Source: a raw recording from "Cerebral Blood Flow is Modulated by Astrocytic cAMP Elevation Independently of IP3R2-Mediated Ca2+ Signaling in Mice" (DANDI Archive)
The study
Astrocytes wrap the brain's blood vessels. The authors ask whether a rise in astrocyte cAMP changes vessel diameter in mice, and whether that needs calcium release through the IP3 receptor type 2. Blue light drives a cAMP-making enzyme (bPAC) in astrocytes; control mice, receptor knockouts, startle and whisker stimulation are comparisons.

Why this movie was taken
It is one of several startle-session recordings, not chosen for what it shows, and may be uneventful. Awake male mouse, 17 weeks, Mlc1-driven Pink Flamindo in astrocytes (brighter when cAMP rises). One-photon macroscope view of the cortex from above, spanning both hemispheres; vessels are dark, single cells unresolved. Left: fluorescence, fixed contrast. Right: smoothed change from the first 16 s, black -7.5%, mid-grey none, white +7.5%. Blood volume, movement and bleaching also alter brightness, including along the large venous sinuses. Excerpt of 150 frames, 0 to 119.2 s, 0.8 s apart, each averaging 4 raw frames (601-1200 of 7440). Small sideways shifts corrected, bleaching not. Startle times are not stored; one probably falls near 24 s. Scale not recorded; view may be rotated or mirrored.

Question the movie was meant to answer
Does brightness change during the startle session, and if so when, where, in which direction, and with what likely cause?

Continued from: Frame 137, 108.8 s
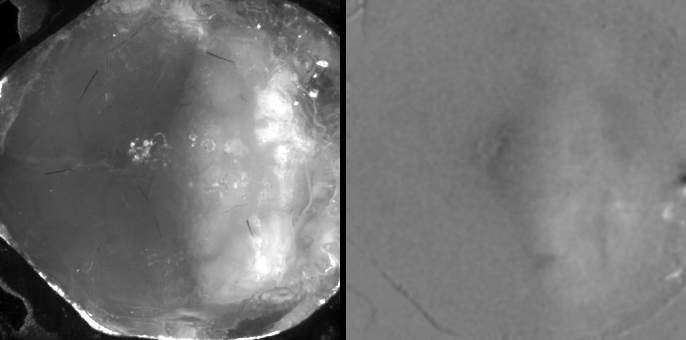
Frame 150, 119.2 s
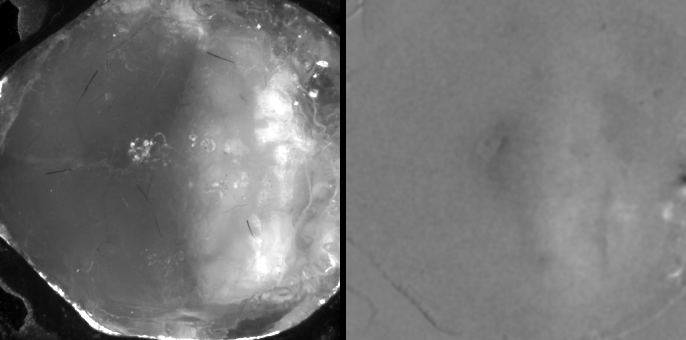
The astrocytes at the posterior end keep a small plateau rather than continuing to fall. Pink Flamindo there stays at about 1% on both sides of the midline, lower in the earlier-plateau hemisphere, a minute after the movement at 53.6 s. It rises by a few tenths of a percent around 115 to 116 s and falls back within 2 s, together with a smaller flicker of the whole cortex, which suits blood volume rather than cAMP. A fine dark vessel line still crosses the plateau, so blood or focus still shapes the signal.

The lateral notch largely clears by 119.2 s, while the dimming where the sinuses meet eases only slightly, so the veins are probably not all changing together.

Overall, the movie shows two movement-linked episodes: one at 23.2 s, probably the startle, and a larger one from 53.6 s, probably spontaneous. Each begins with fast brightening, largely a loss of absorbing blood, and is followed by a slower venous phase and weak, lasting brightening at the posterior end. That slow part may include cAMP, but no strong cortex-wide astrocyte response is shown.

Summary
Astrocytes contact the brain's vessels, and noradrenaline can raise their cAMP over tens of seconds, although a single startle did not do so detectably in auditory cortex (PMC6981284). Pink Flamindo reports cAMP, but blood and movement also alter its brightness. The tissue was steady within about half a percent until 22.4 s. From 23.2 to 28 s a flinch brought fast, reversing changes along a V-shaped course and at its lateral end. Paired oblique bands, probably the transverse sinuses, then brightened, as if holding less absorbing blood, and faded by about 43 s. Meanwhile the posterior tissue brightened to roughly 2 to 4%, half of it within 2.4 s and the rest by 38 s, and held to 53 s. The rest of the cortex rose by only about 0.4% and slipped back.

A second episode began at 53.6 s. Brightening reached about 14% at 56.8 to 57.6 s and collapsed from 58.4 s. The venous bands returned at about 61 to 63 s, beside darkened small vessels, and faded by 73 s. A bilateral posterior brightening of 1 to 2% remained, stepped down at 102 to 105 s as the sinuses darkened, and held near 1% to 119.2 s.

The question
The movie answers partly. Brightness clearly changes in two episodes. The first, at 23.2 s, coincides with a jolt in four other startle recordings of the series, so it is probably the startle; none of those jolts at 53.6 s, so the second is probably spontaneous movement. Fast changes go both ways (darkening at 24.0 s, brightening at 25.6 and 56.8 s) and are probably swings in venous and tissue blood, with movement adding. The bands at 34.4 and 63.2 s are probably venous. Slow posterior brightening (to 52.8 s, then 78.4 to 119.2 s) is the best cAMP candidate, but its fast start and its drop with the sinuses point to a blood component, and lasting defocus is not excluded. No strong widespread cortical cAMP rise is shown.

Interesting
1. The oblique bands brighten twice, outlasting the movement, and the same Y appears at about 34 s in the other recordings. In other work, draining and meningeal veins lose blood at the onset of locomotion (PMC11931294). I am fairly confident of a vascular origin, but not whether the veins empty or carry better-oxygenated blood. Imaging absorption at two wavelengths with body motion and intracranial pressure would test it.

2. The slow signal lies mostly beyond those bands, so midbrain or cerebellar astrocytes may contribute rather than neocortex. Four other recordings hold a similar posterior plateau, so it is not a quirk of this mouse. Confidence in cAMP is low, because expression and optics also change at this boundary. Histology aligned to the window, plus a cAMP-insensitive Pink Flamindo control, would help; blocking beta receptors would test noradrenaline's role.

3. The stronger side switches: the plateau before 53.6 s favours one hemisphere, the later residue the other. Dark branching vessels appear on the losing side at 58 to 68 s, so dilation there may mask part of its signal. A patch of light-dark spots at the posterior rim appears at 55.2 s and persists to 119.2 s, suggesting that tissue or fluid did not fully resettle. Repeated startles with face video and focus tracking would test this.

